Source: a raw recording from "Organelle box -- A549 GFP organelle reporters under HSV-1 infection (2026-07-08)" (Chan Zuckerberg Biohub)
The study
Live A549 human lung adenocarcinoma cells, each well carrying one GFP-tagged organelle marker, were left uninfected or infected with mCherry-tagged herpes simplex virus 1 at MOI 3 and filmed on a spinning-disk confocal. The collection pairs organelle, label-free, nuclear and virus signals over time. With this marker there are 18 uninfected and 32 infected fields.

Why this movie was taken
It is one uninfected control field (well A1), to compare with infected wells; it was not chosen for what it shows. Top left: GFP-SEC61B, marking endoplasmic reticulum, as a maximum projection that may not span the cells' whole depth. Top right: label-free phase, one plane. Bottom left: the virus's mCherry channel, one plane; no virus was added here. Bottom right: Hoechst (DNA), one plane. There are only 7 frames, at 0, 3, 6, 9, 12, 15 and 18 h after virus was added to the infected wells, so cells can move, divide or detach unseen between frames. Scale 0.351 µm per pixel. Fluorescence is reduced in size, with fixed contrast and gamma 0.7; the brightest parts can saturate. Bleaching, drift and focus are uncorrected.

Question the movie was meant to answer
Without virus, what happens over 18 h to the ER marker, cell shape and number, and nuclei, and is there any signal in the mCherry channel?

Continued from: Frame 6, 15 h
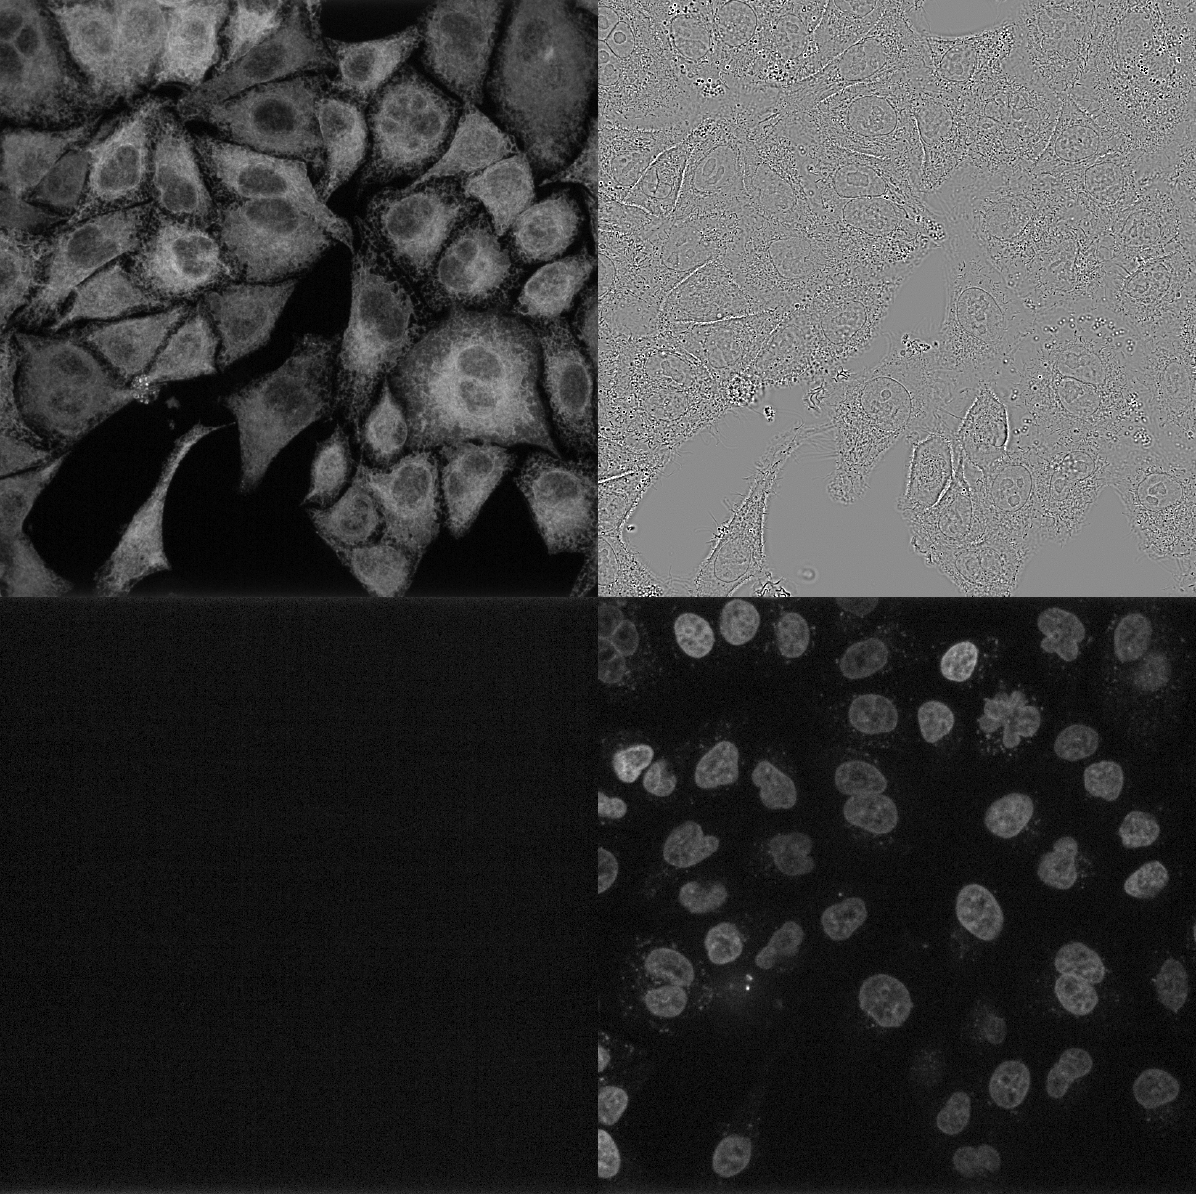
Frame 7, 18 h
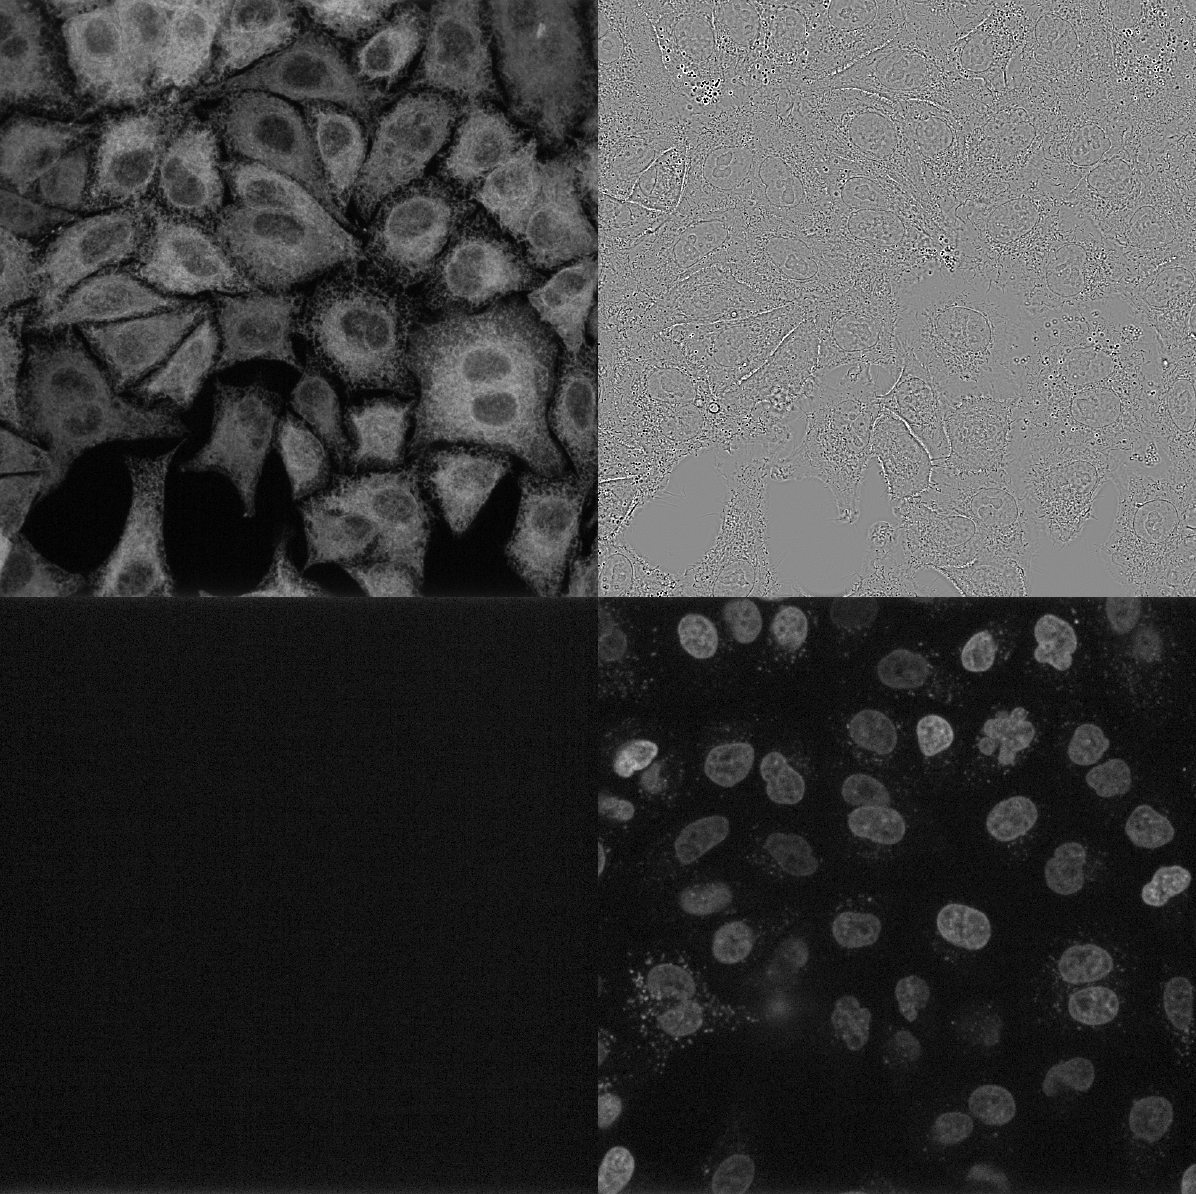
By 18 h the uninfected cells are mostly spreading rather than dividing, and no clearly mitotic cell is present. One dim cell beside the central gap has apparently become two dim cells whose smaller, lobed nuclei each hold about half the earlier Hoechst signal, probably a division completed unseen between frames, perhaps with imperfect segregation. The cell across from it has broadened from an elongated to a round, flat shape, its lacy peripheral ER extending into much of the gap. Small recent daughters below it and at the right have also widened, probably through renewed adhesion and protrusion.

The large binucleate cell stays undivided, its two nuclei now clearly apart within one SEC61B network, which strengthens the case for failed cytokinesis. More Hoechst puncta surround the paired nuclei at lower left, perhaps dye in lysosomes or engulfed debris; the SEC61B-bright fragments beside that cell are gone, and its margin now extends past where they lay.

Over 18 h without virus, cells multiplied and filled space, interphase ER remained reticular, abnormal nuclei persisted and mCherry stayed empty.

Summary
These uninfected A549 cells are adherent epithelial tumour cells that keep moving, dividing and re-spreading, with one continuous ER network supporting each cycle. In interphase, SEC61B marks reticular ER, dense near the nucleus and joined to its envelope. At 0 h, islands with free space between them already held lobed and paired nuclei, one probable dying cell and a rounded edge cell that had probably divided by 3 h. A cell that rounded up at 3 h had become two by 6 h, when another was at plate stage with no nuclear SEC61B rim. Most divisions fell between 6 and 15 h: three cells were condensed at 9 h, and flattened daughters with reticular ER and re-formed envelopes followed. At 12 h a marker-bright cell looked to be in telophase, but by 15 h it was one cell with two nuclei, probably after failed cytokinesis. At 15 and 18 h no clear mitosis remained, while cells spread into the gaps. Most events were inferred across 3 h intervals.

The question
Partly answered. Without virus, interphase ER stays reticular throughout and reorganises most visibly in rounded mitotic cells (6, 9 and 12 h). Nuclear profiles rise from about 36 to just over 50 between 0 and 18 h, from divisions and perhaps some cells entering the field; paired and lobed nuclei make this an imprecise cell count. Cells flatten, round up and re-spread, and SEC61B-labelled cells go from covering about half of the field to more than four fifths. Most nuclei remain smooth, but abnormal ones exist from the start. Typical nuclear Hoechst brightness falls by about half, which bleaching or sharing of dye at division could explain. The mCherry channel shows no cellular signal in any frame: cells match the empty substrate beside them to within one grey level, whereas an infected field on the same scale lights up clearly from 9 h. Exact rates, fates and marker amounts remain unresolved, because sampling is sparse, bleaching uncorrected and only one field is described.

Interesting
1. The marker-bright cell has one nucleus at 9 h, looks like telophase at 12 h, and holds two nuclei in one ER network at 15 and 18 h. Furrow regression would make it tetraploid and could explain other paired nuclei. Fairly confident; fusion remains possible. Test: film every 5 minutes with membrane and midbody markers.

2. Some mitotic cells concentrate SEC61B into bright patches: at opposite ends of one at 6 h, and between and beyond DNA clumps in others at 9 and 12 h; another rounded cell at 9 h looks more even. A mitotic cell in a second uninfected well has them too, so they are not peculiar to this field. ER does gather at spindle poles in HeLa cells (PMC13337110), but the 6 h patches lie at the cell's edge, so stacked ER or a tag artefact remain possible. Low confidence in the cause. Test: tubulin co-imaging, untagged ER markers and electron microscopy.

3. The upper petal-like nucleus has fewer lobes by 15–18 h, whereas its neighbour stays petal-like. Lobes may smooth as cytoskeletal force or lamina changes. Low to moderate confidence; rotation or replacement could mimic this. Test: frequent 3D imaging with lamin labels and cytoskeletal inhibitors.

